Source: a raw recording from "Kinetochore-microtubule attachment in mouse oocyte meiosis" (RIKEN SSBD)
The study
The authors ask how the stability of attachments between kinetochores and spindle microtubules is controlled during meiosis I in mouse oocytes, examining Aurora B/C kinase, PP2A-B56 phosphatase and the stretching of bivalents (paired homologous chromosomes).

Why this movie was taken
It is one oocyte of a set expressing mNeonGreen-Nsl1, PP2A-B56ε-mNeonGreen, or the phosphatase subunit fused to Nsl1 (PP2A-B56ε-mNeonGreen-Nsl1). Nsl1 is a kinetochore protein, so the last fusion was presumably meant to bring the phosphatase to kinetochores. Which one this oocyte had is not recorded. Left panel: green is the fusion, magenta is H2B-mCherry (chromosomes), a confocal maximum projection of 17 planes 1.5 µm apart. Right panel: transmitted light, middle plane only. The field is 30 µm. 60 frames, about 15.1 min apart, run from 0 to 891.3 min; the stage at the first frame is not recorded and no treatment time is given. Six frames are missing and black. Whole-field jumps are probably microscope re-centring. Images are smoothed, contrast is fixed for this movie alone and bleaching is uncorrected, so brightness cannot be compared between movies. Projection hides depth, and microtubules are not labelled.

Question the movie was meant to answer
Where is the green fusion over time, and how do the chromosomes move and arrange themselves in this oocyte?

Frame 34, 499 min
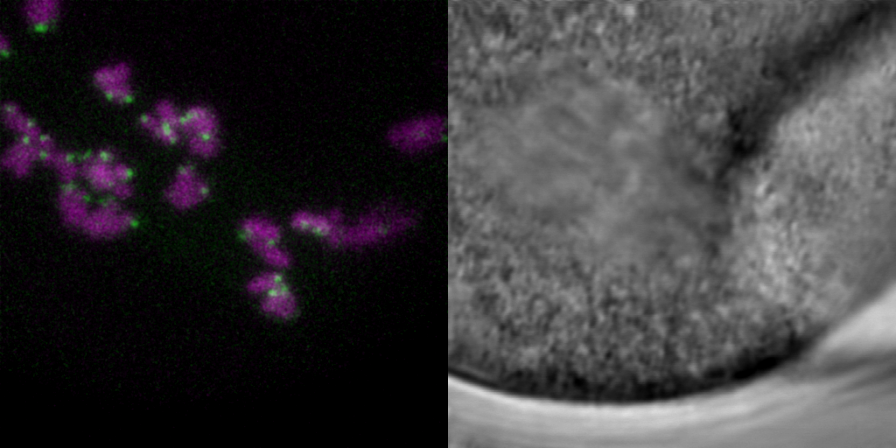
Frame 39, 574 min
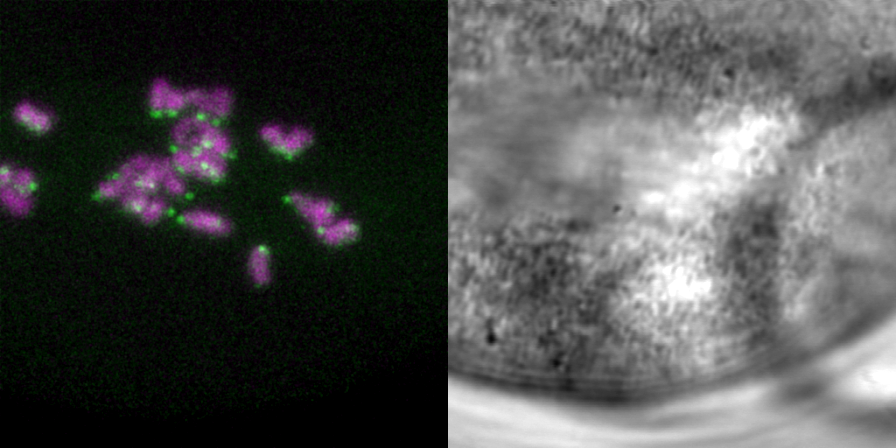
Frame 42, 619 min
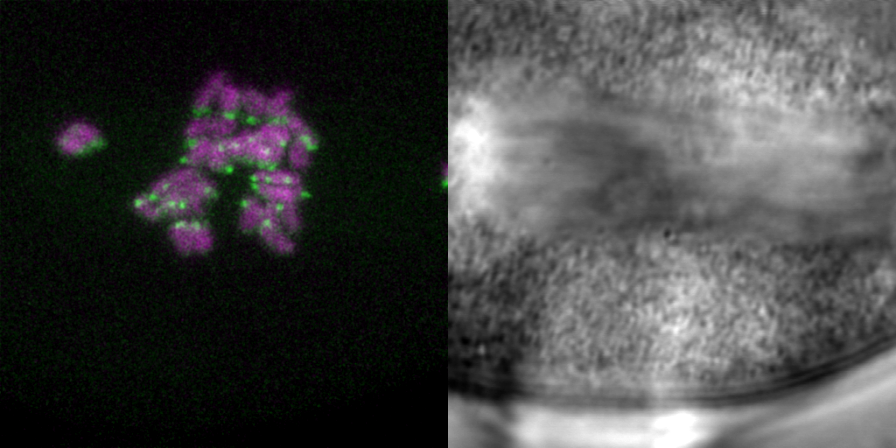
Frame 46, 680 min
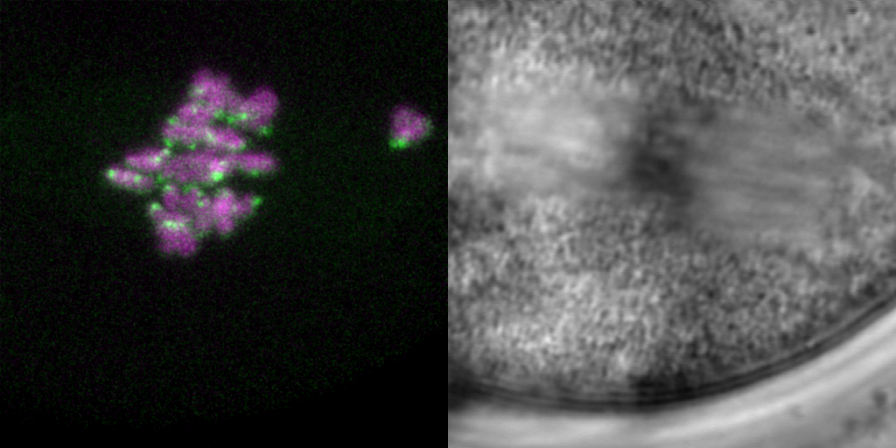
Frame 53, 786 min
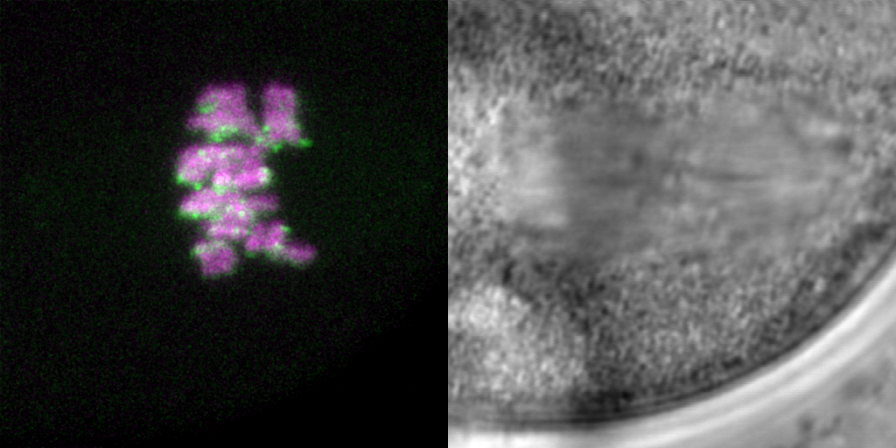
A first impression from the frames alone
The fusion coats whole chromosomes only in meiosis II and only in the oocyte. In the frames, the fusion stays in discrete kinetochore foci through meiosis I. From about 529-574 min it outlines chromosome arms, settling at about half of focus brightness (notes 13-18), while polar body chromatin has no measurable fusion signal. Chromatin that came from the same anaphase therefore differs according to which cytoplasm it lies in. Known from mitosis: RepoMan brings PP2A-B56 to chromatin (PMC4703885, cited in the notes). Inference: a regulator specific to meiosis II, or to ooplasm, opens a chromatin binding site. Slow build-up of overexpressed fusion that overflows saturated kinetochores is a simpler alternative.

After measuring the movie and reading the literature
Egg chromosomes gain a coat, polar body's stay bare
In two of four mouse eggs filmed, a glowing protein first seen at the chromosomes' microtubule attachment sites spread over whole chromosomes after the first division, while the chromosomes discarded into the polar body stayed almost bare; the cause is untested.

The tests that would settle the cause cannot be run here: metaphase I-arrested oocytes, a dose series, a B56 mutant, and raw stacks of known construct. What follows separates what is seen from what is guessed.

Seen in 2 of 4 oocytes: the green fusion is confined largely to kinetochores in meiosis I, then spreads over whole chromosomes in meiosis II. In the main movie arm signal rises from 0.04 to 0.51 of focus brightness. Corrected for kinetochore glow, chromatin excess goes from 0.047 to 0.331 in main and from 0.058 to 0.270 in L20, and does not rise in L1 or L9. Bleed-through fails as an explanation, because L1 has similar red without the green; L9 is dimmer in red and a weaker control.

Seen in both coated oocytes: polar-body chromosomes are nearly bare. In L20 their kinetochores are visible while the arms show 0.02-0.04 green per red against 0.71-0.76 in the oocyte. Depth and projection do not produce that; black clipping hides at most a weak coat. One frame speaks against a lasting difference: just after anaphase, at L20 frame 28, arm-to-focus ratios are equal (0.11 and 0.12). The difference grows later. Stray ooplasmic chromosomes are coated.

The start is uncertain. I first saw a faint rise before anaphase I, but bare L1 shows the same slope, so I withdraw that. Diffuse signal is visible at 393-423 min, and a coat is measurable by 529 min.

Untested: why. Slow build-up of an overexpressed B56 fusion on weak chromatin sites is slightly favoured, because polar-body kinetochores are about five times dimmer, suggesting short supply there. But two measurements go against it. Kinetochores are not shown to be saturated, since their signal falls after anaphase in bare oocytes too; and cytoplasmic signal does not rise in coated oocytes, while in L1 it does without a coat. A docking site opened after anaphase I is nearly as likely. Age and stage cannot be separated, as both coated oocytes divide at almost the same time.

The coated oocytes probably carry the B56ε-Nsl1 fusion and the bare ones Nsl1 alone, from file names, earlier anaphase and a visible midbody; my midzone measurement did not separate them.

The source paper could not be read. Nearest in print is the report that shugoshin overexpression spreads PP2A to oocyte arms. What remains new is the growth after anaphase I and the oocyte/polar-body difference, in two oocytes.

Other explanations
1. A chromatin docking site opened after anaphase I, perhaps only in ooplasm (RepoMan, shugoshin arm pool or other). About 40%. For: growth follows anaphase I; cytoplasm does not rise; L20 gains its coat sooner after anaphase than main (arm/focus 0.24 against 0.11 at +10 frames); low polar-body arm/focus in later frames. Against: equal arm/focus in the polar body at L20 f28; polar-body supply and cell-cycle state unknown; no arrested metaphase I control.
2. Different expression level or ageing in culture. About 12%. For: construct unrecorded, two per group. Against: L1 and L9 filmed for as long remain bare.
3. Bleed-through, haze, projection overlap or depth. About 3%. Against: haze control, L1, and visible polar-body kinetochores over dark arms.

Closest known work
Nearest: PMC8967304 (opened, passages read), which states that forced overexpression of Sgo in oocytes extends SGO and PP2A to chromosome arms. Same: overexpression places PP2A on oocyte arms. Differs: here B56ε or its Nsl1 fusion is (probably) expressed. Left as new: the growth after anaphase I and the difference between oocyte and polar body.
PMC4703885 (opened, passages read): RepoMan recruits PP2A-B56 on mitotic chromosomes, promoted by Cdk1. Same: a scaffold. Differs: mitosis, no two-compartment difference.
PMC7108865 (opened, passages read): B56 binds RepoMan and KIF4A; B56 and chromosome binding by KIF4A are mutually exclusive, which argues against KIF4A.
PMC6398977 (opened, passages read): B56ε carries the motif for Sgo2 binding; HeLa cells, no arm coat seen in passages.
PMC7072534, PMC12357305, PMC12436617 (opened, passages read): oocyte PP2A at centromeres and kinetochores; no arm coat in meiosis II in passages read.

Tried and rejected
Withdrawn after the extra test: onset before anaphase I (same slope in bare L1), kinetochore saturation as evidence for overflow (bare oocytes drop too), and the midzone as a measured construct marker. Rejected: bleed-through, haze, saturation on chromosomes, depth. Axial against volumetric coat: red and green widths nearly equal in oocyte chromosomes, so no scaffold can be singled out. Clock time against stage cannot be separated: both coated oocytes divide at f23-24. Projection and processing: overlap does inflate compact telophase sets (main f3, L20 f25-27, L9 f34-36), which were not used. Black clipping hides weak polar-body signal (zero fraction 0.50-0.86 around it in L20), but an arm signal at the oocyte's arm/focus ratio would read about 10-13 and reads 1.0-1.5.

